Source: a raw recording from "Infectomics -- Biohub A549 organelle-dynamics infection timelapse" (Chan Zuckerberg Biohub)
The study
Live human lung adenocarcinoma A549 cells carrying a fluorescent organelle reporter and a viral-infection sensor are filmed in 3D on a combined label-free and light-sheet microscope, with and without flavivirus. With this marker, six fields are uninfected (well C1) and six received Zika virus at MOI 5 (well C2).

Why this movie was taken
It is one uninfected control field (no virus or vehicle), for comparison with the Zika fields. Top: fluorescence; green is G3BP1, a cytosolic protein that gathers in stress granules; magenta is the mCherry infection sensor. From general knowledge, not the record, such sensors are anchored in the endoplasmic reticulum and move into the nucleus once viral protease cuts them. Bottom: label-free phase, one plane of the same field. 66 frames, 10 min apart, from 3 to 13.83 h after the other wells were infected; 0.187 µm per pixel. Fluorescence is a projection that may not span the whole cell depth, shown with gamma 0.7 and fixed contrast; the brightest parts can saturate. Bleaching, drift and focus are uncorrected. Fields of one well may overlap. The field was not chosen for what it shows and may be uneventful.

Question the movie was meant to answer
Without virus, how do G3BP1, the sensor signal and the cells look and behave over these hours?

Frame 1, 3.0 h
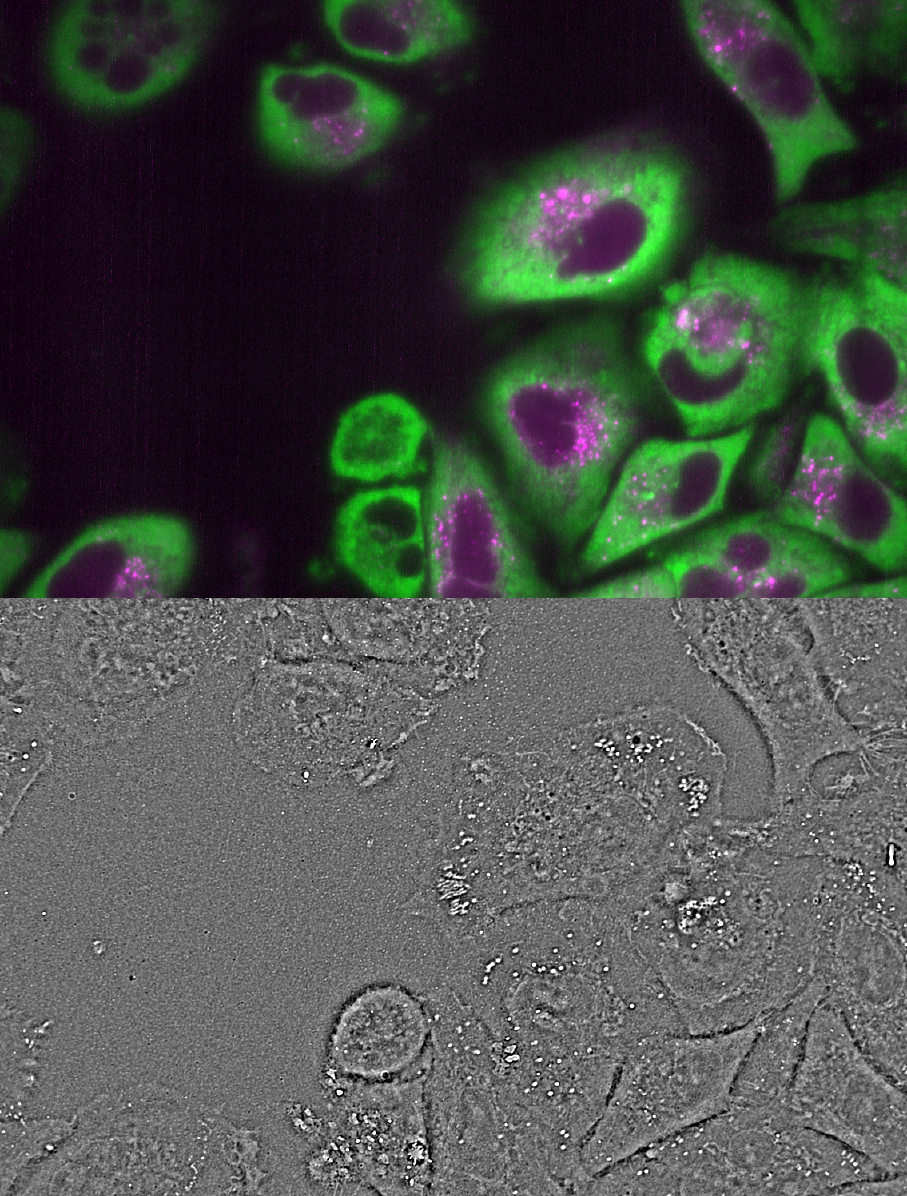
These A549 cells, a lung adenocarcinoma line, are the uninfected baseline, and G3BP1 reports whether they are stressed. G3BP1 is an RNA-binding protein that normally stays dispersed in the cytosol. In other work, when translation initiation stalls and untranslated mRNA accumulates, it condenses with that mRNA into stress granules. The mCherry sensor should stay outside the nucleus until a flavivirus protease cuts it, so this field shows how both reporters behave without that protease.

At 3 h, the cells show no clear stress response: G3BP1 fills the cytoplasm smoothly and is excluded from nuclei, with only an occasional small bright spot. The sensor concentrates in puncta beside the nucleus. These are probably lysosomes or related compartments holding acid-resistant mCherry, rather than a plain ER network. Nuclei also carry a faint, even mCherry signal, so weak nuclear signal alone cannot mean infection here.

Most cells are spread flat at the edge of a cell-free gap. The large edge cell carries refractile granules, probably lipid droplets or lysosomes, but the dense speckle over the lower compact cell is a fixed pattern of the phase optics, not its contents. Individual cells vary: one nucleus is bent into a crescent around a round, sensor-rich region, perhaps an engulfed cell or swollen compartment. Two compact neighbours have bright G3BP1 and little sensor; the upper one is rounded, possibly for division or from poor attachment.

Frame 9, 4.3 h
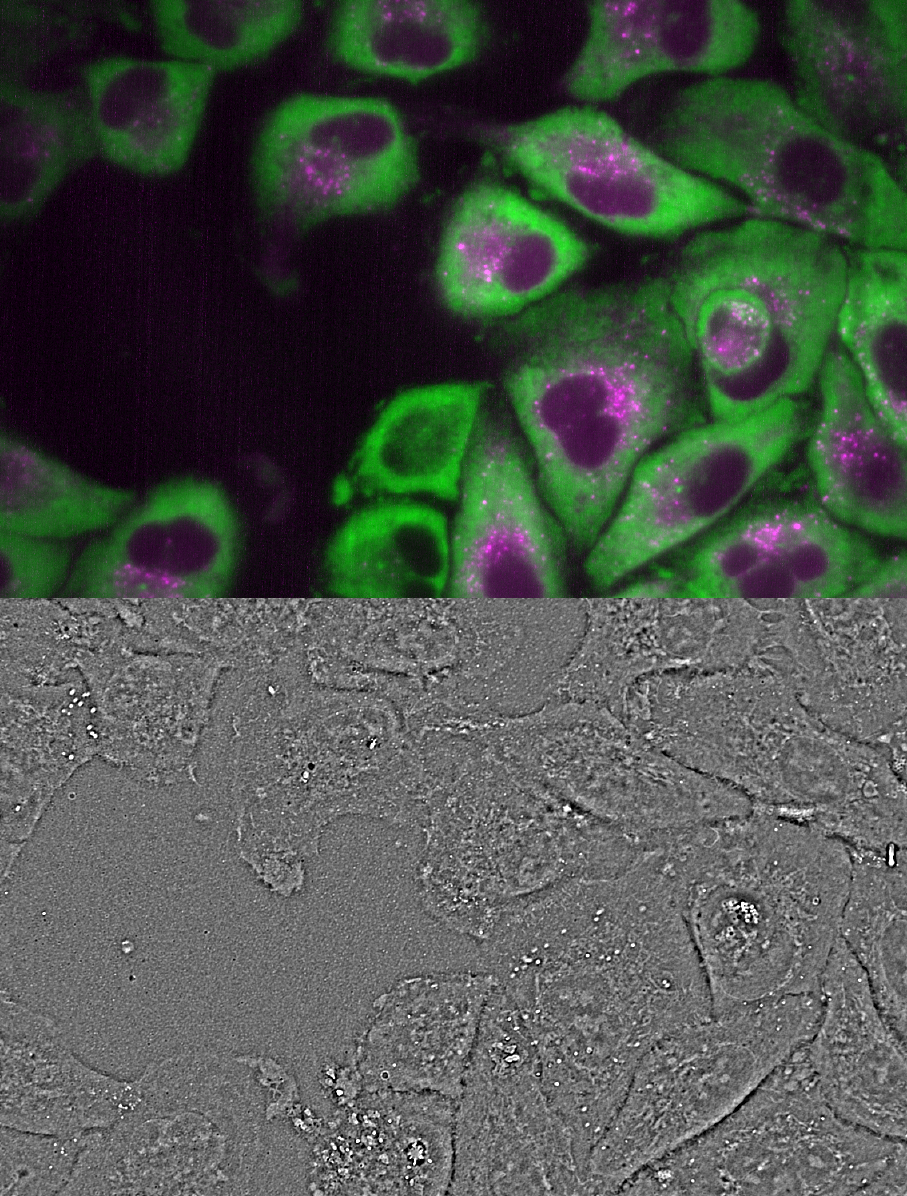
The large cell at the gap edge goes through mitosis, showing that this uninfected population is proliferating. It is flat with an intact nucleus at 3.5 h, then rounds up by 3.7 h. G3BP1 floods the former nuclear space as the nuclear envelope opens, leaving only a small dark patch, probably chromosomes. By 3.8 h two daughters have rebuilt nuclei that exclude G3BP1 again, and by 4.3 h they have spread. Twenty minutes is fast for a whole mitosis. The sensor puncta are shared between the daughters, and no granules appear, so this brief loss of compartments is neither stress nor protease cleavage. A second cell, at the gap's far corner, also rounds with diffuse G3BP1 at 3.7 h, probably dividing.

The rounded compact cell flattens without dividing, so it was probably re-spreading, perhaps after an earlier division. Neighbours extend into the gap. Beside the crescent nucleus, a sharper G3BP1 rim now encloses sensor and refractile granules, favouring an engulfed cell or large vacuole.

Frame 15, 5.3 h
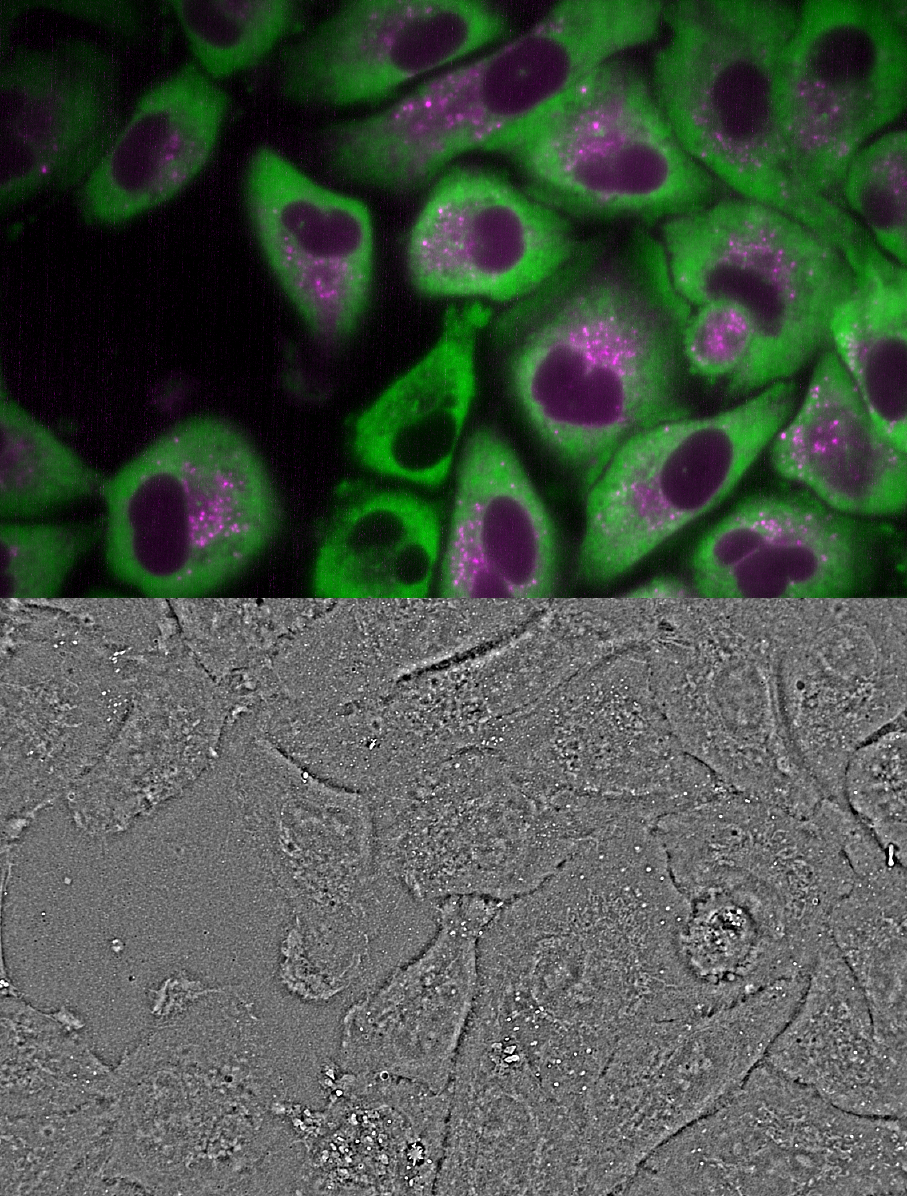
The uninfected cells are closing the gap by migrating, still without a stress response. The cell at the upper gap edge lengthens and advances, its nucleus moving about 15-20 µm in the hour. Phase shows its thin lamella reaching well beyond the G3BP1-rich body. The cell on the opposite side ruffles and spreads, probably through actin-driven protrusion. Its sensor puncta move from one side of the nucleus to another, as expected if lysosome-like organelles and nucleus reposition during migration.

The upper compact cell, already flattened, keeps a short D-shaped outline until about 4.8 h, then pushes out a narrow process that reaches its neighbour by 5.3 h. Its nucleus becomes sharper, probably because less cytoplasm now lies over it.

The crescent nucleus swings around the sensor-rich body, which ends up smaller at the host's edge, with a weaker G3BP1 rim. Degradation, expulsion or a change of depth could explain this. G3BP1 remains dispersed, and no nucleus gains obvious sensor signal.

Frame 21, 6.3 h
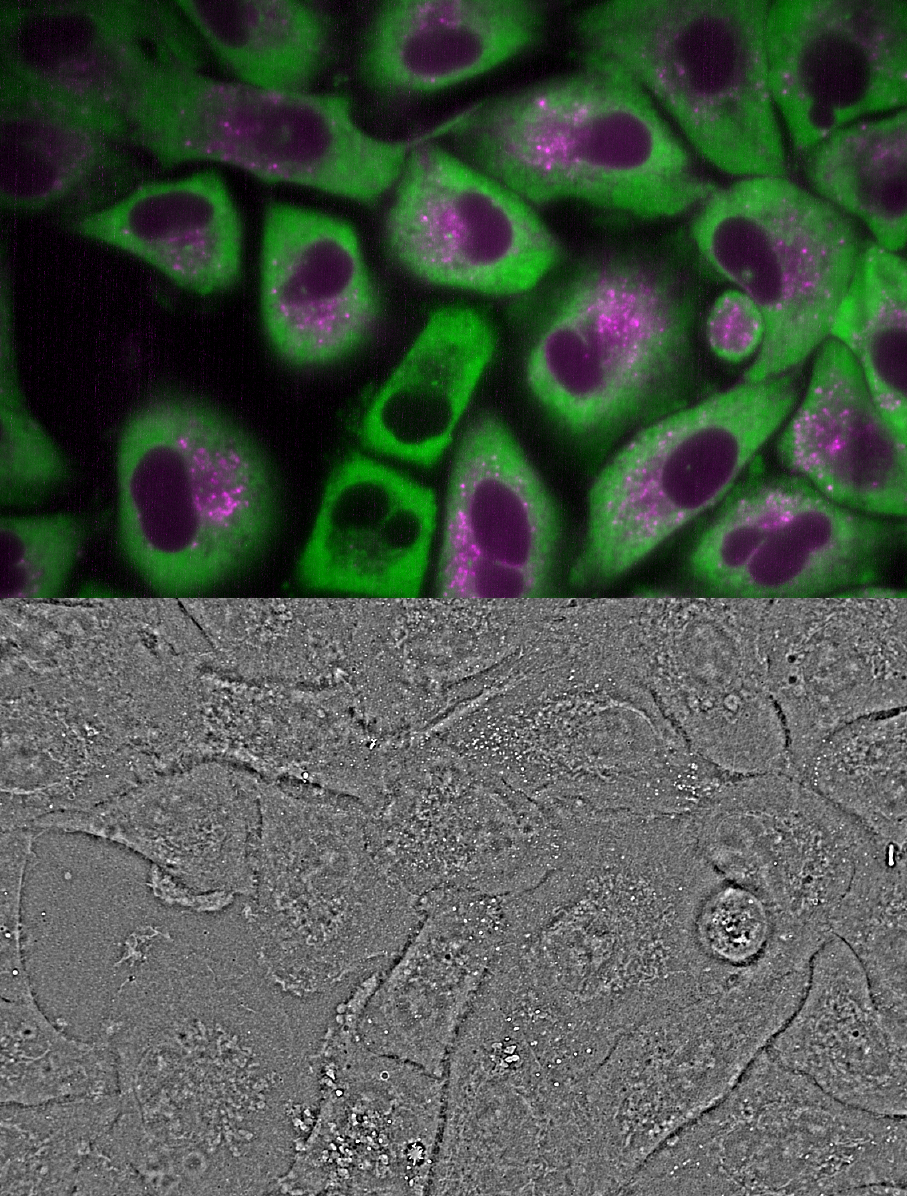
The monolayer is filling the gap by recruiting cells from behind the edge. The long cell in the second row is the fastest, its nucleus travelling nearly 40 µm in the hour, with sensor puncta initially ahead of it. The cell narrows into a trailing tail as it moves in behind the edge cell, whose own lamella pushes into the gap. This fits front protrusion with actomyosin-driven rear retraction, though neither actin nor myosin is labelled.

The upper compact cell's narrow process widens until the cell is nearly rectangular, so it is probably still spreading; a few tiny G3BP1 points do not build into stress granules.

The sensor-rich body rounds up with its own thin G3BP1 rim as the host nucleus relaxes from crescent to oval. It barely shrinks, which weakens degradation and favours expulsion, or a small rounded cell or apoptotic fragment that had indented the host. Elsewhere G3BP1 stays diffuse and nuclei show no clear sensor gain, so fast migration alone triggers neither reporter.

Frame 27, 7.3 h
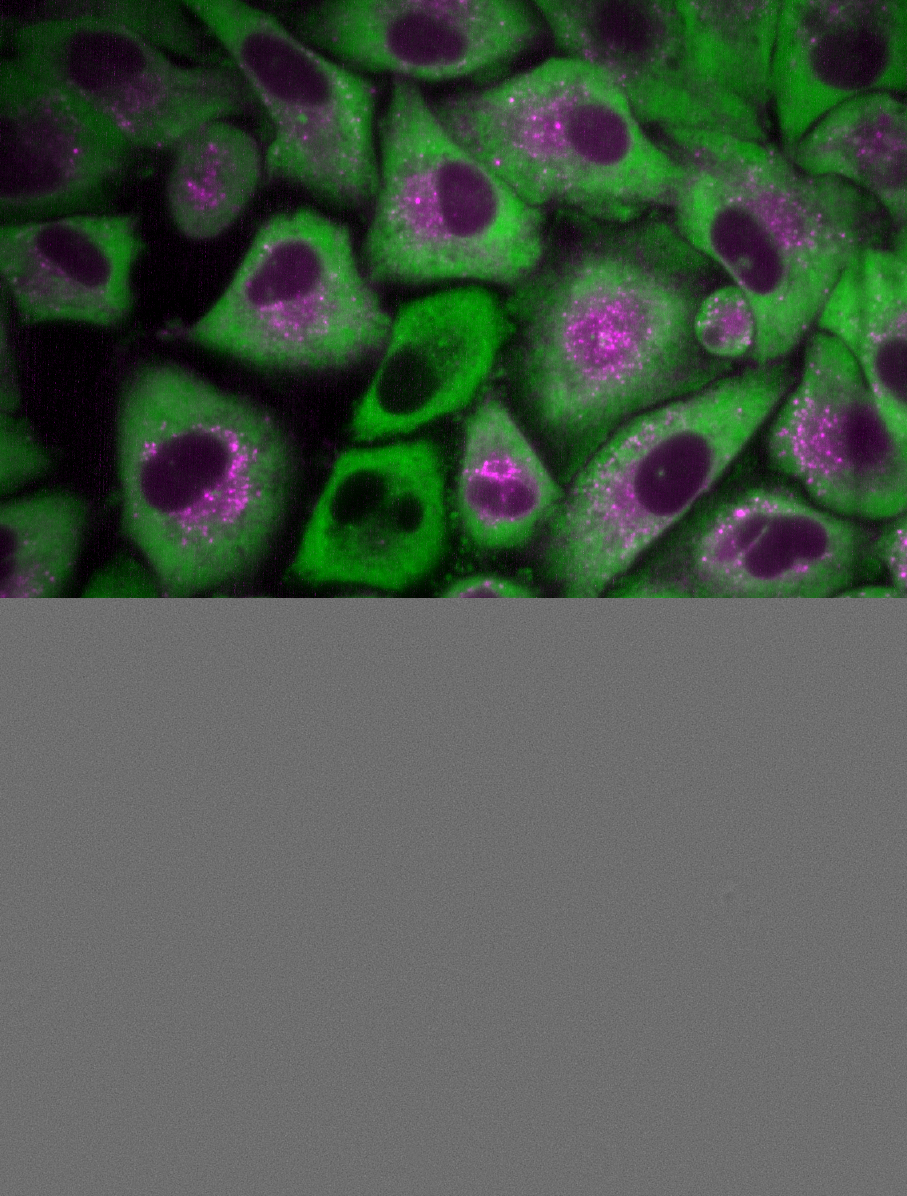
Two more cells rounded within the hour, one clearly completing mitosis, so proliferation continues as the gap closes. Beside the compact pair, a cell with an intact nucleus at 6.8 h lets G3BP1 into the nuclear space by 7.0 h, rounds and narrows at a waist by 7.2 h, and by 7.3 h has an upper daughter whose nucleus excludes G3BP1; its sister is partly visible at the field edge. This matches the first division's fast timing. G3BP1-containing specks around it are probably retraction-fibre or bleb remnants, not stress granules.

The fast second-row cell rounds abruptly between 7.2 and 7.3 h and loses its dark nucleus, probably entering mitosis, though detachment remains possible.

In the central cell, sensor puncta come to cover the nucleus. They stay punctate, and phase still shows an oval outline there at 7.2 h, so organelles probably overlie the nucleus rather than sensor entering it. Phase is blank at 7.3 h.

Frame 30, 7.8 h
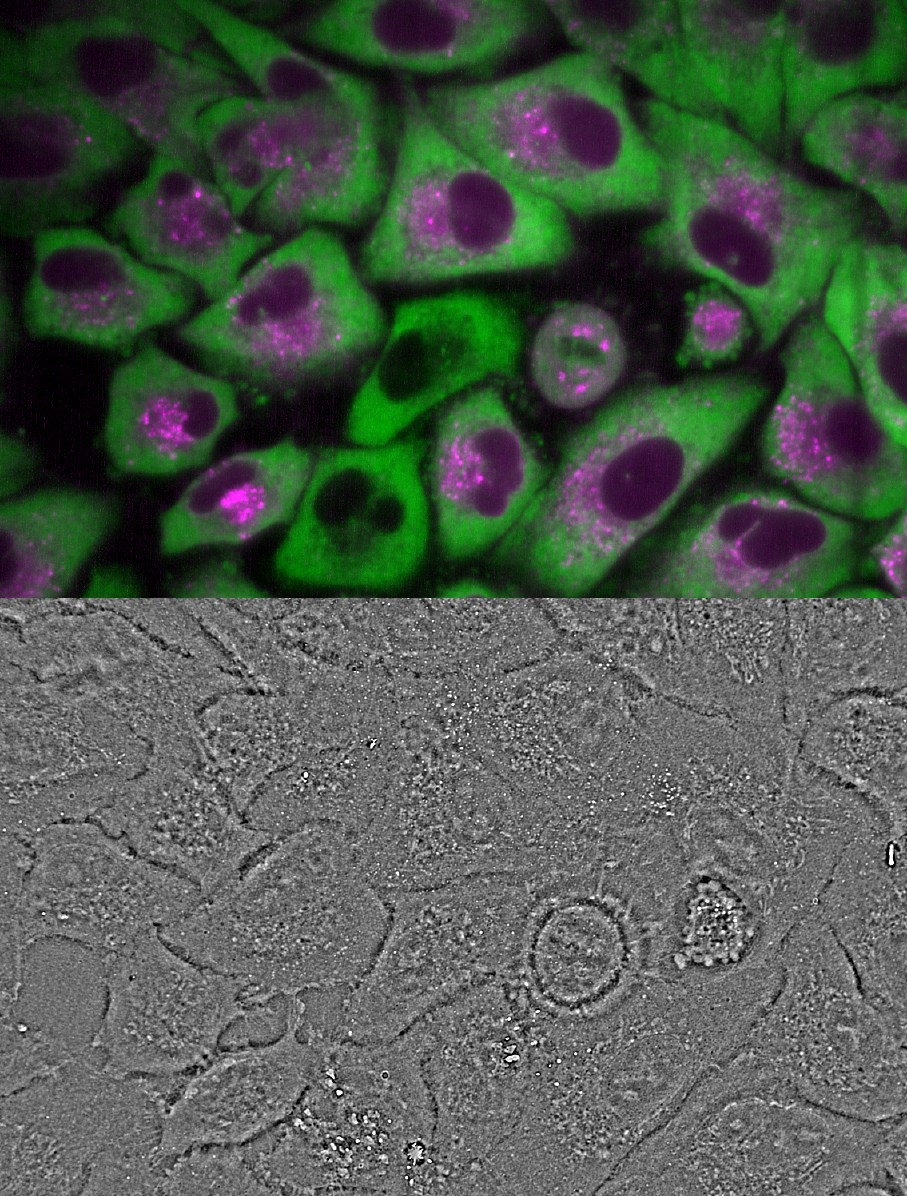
Division, more than migration, is now driving change in this uninfected field. The fast second-row cell was indeed dividing, not detaching: phase resolves two round daughters at 7.5 h, and both have flattened by 7.8 h. The large cell at the gap edge has an intact nucleus at 7.3 h, G3BP1 entering the nuclear space at 7.5 h, and a contracted, blebbing body at 7.7 h. By 7.8 h it is two spread daughters with G3BP1-excluding nuclei. The blebs probably reflect cortical contractility during late mitosis; here they end in division, not death. Each daughter inherits sensor puncta, tightly clustered beside its nucleus.

The central cell has rounded on retraction fibres, with G3BP1 between two dark bars, probably separating chromosomes. Its earlier puncta clustering may therefore have been premitotic.

The sensor-rich body now blebs and looks granular, favouring a small dying cell or apoptotic fragment. Surviving cells still show no stress granules or clear nuclear sensor gain.

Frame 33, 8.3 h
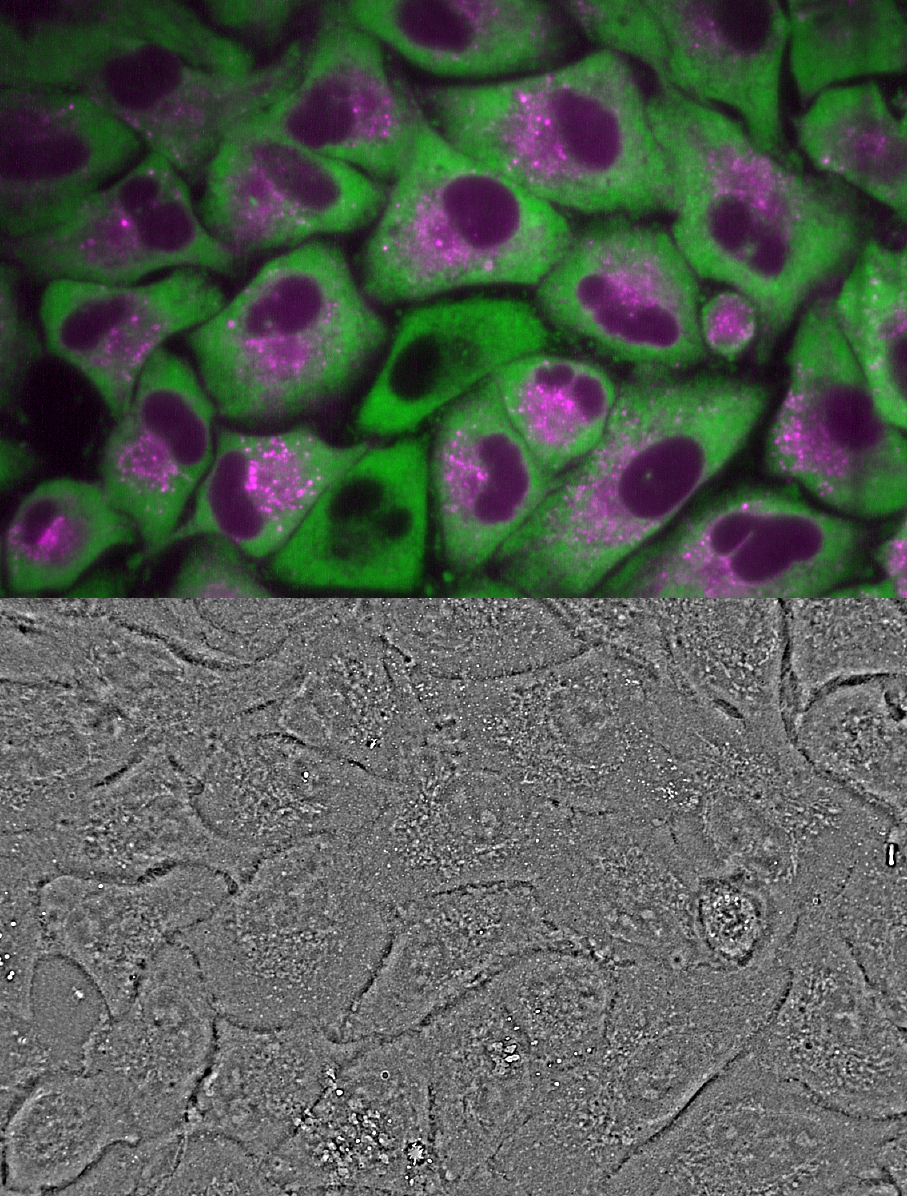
The central cell completes mitosis, confirming that its two dark bars were separating chromosomes. By 8.0 h each daughter has a narrow nucleus that excludes G3BP1, so the nuclear barrier is back within about 10 min, and by 8.3 h both have spread over the space the rounded cell had vacated. Sensor puncta sat at the outer, pole side of each chromosome mass and remain there beside the new nuclei, as expected if lysosome-like organelles gather around the centrosomes. The nuclei then swell and become lobed around these clusters, so lobed nuclei here can be a normal postmitotic shape.

In one edge-cell daughter, the tight puncta cluster disperses by 8.2 h, probably as organelles resume outward transport. A cell at the far corner of the remaining gap rounds at 8.2 h and is flatter with a reformed nucleus at 8.3 h, probably another division.

The small granular body loses most of its blebs and shrinks slightly, consistent with dying. Elsewhere G3BP1 stays mostly diffuse, without convincing stress granules, and nuclei show no clear sensor gain: the slight brightening of the whole sensor channel at 8.3 h also lifts the dark background and occurs in other fields, with or without virus, so it is not a cell response.

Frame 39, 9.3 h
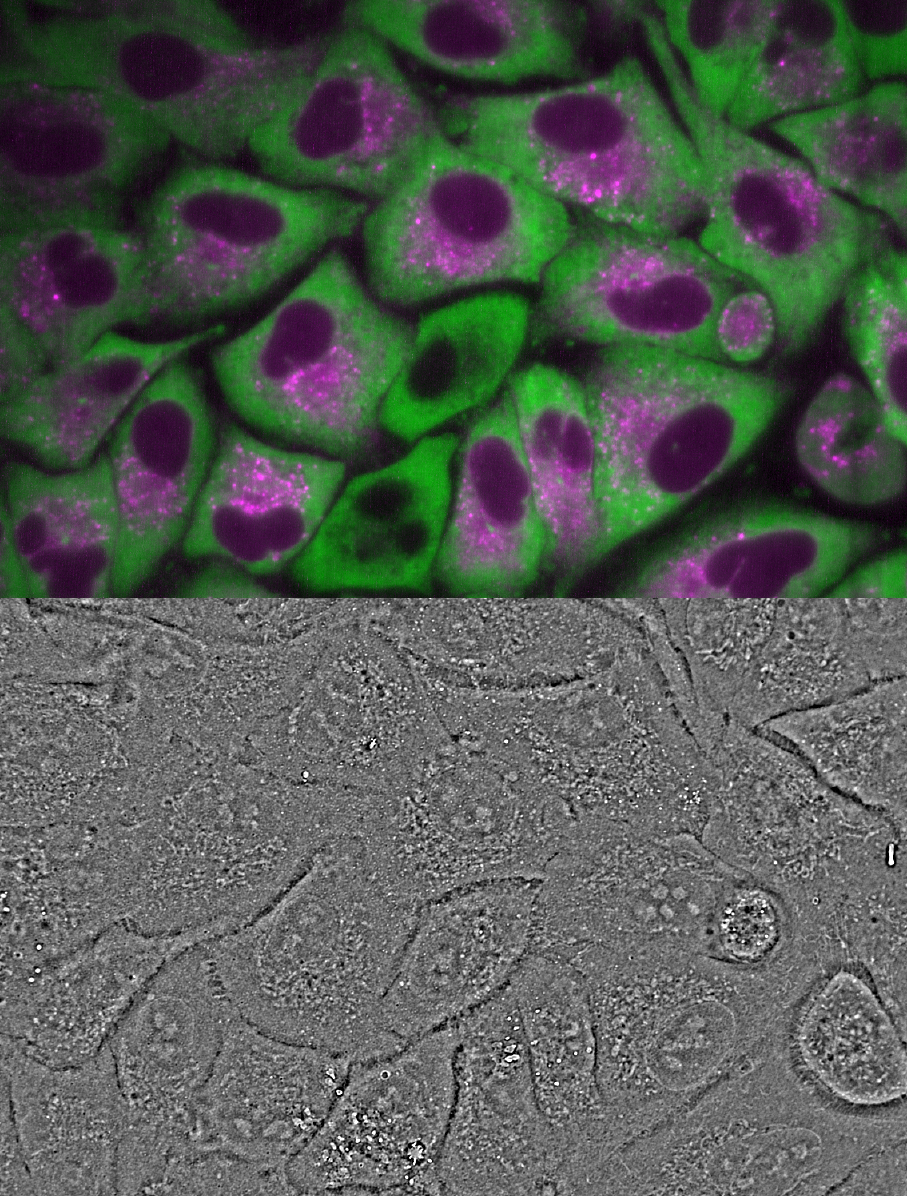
The uninfected layer now packs together while its postmitotic cells return to interphase, and division continues elsewhere. The last open space at the gap's far corner is filled by 8.7 h. Near the upper right edge, two neighbouring cells round at 8.5 h, one with G3BP1 already hazing its nuclear space at 8.3 h; by 9.0 h they have flattened again around G3BP1-excluding nuclei. At least one probably divided, although the field edge cuts them.

In the edge-cell daughter next to the sensor-poor pair, the tight sensor cluster loosens into scattered puncta as the nucleus swings about a quarter turn. The cluster stays in the nucleus's concave side, as expected if nucleus and centrosome reorient together, though no centrosome is labelled. One central daughter's nucleus becomes a smoother bean while its sister, squeezed into a narrow cell between neighbours, remains bilobed, so lobing resolves at different rates.

The large cell at the right rounds between 9.2 and 9.3 h. G3BP1 enters much of its nuclear space and sensor puncta redistribute around a curved dark band, probably condensed chromosomes, so this is likely mitosis.

The small granular body persists without further shrinkage, which weakens progressive breakdown. Its G3BP1 rim is sharper against the neighbour, so partial engulfment remains possible. Elsewhere no clear stress granules or nuclear sensor gain appear.

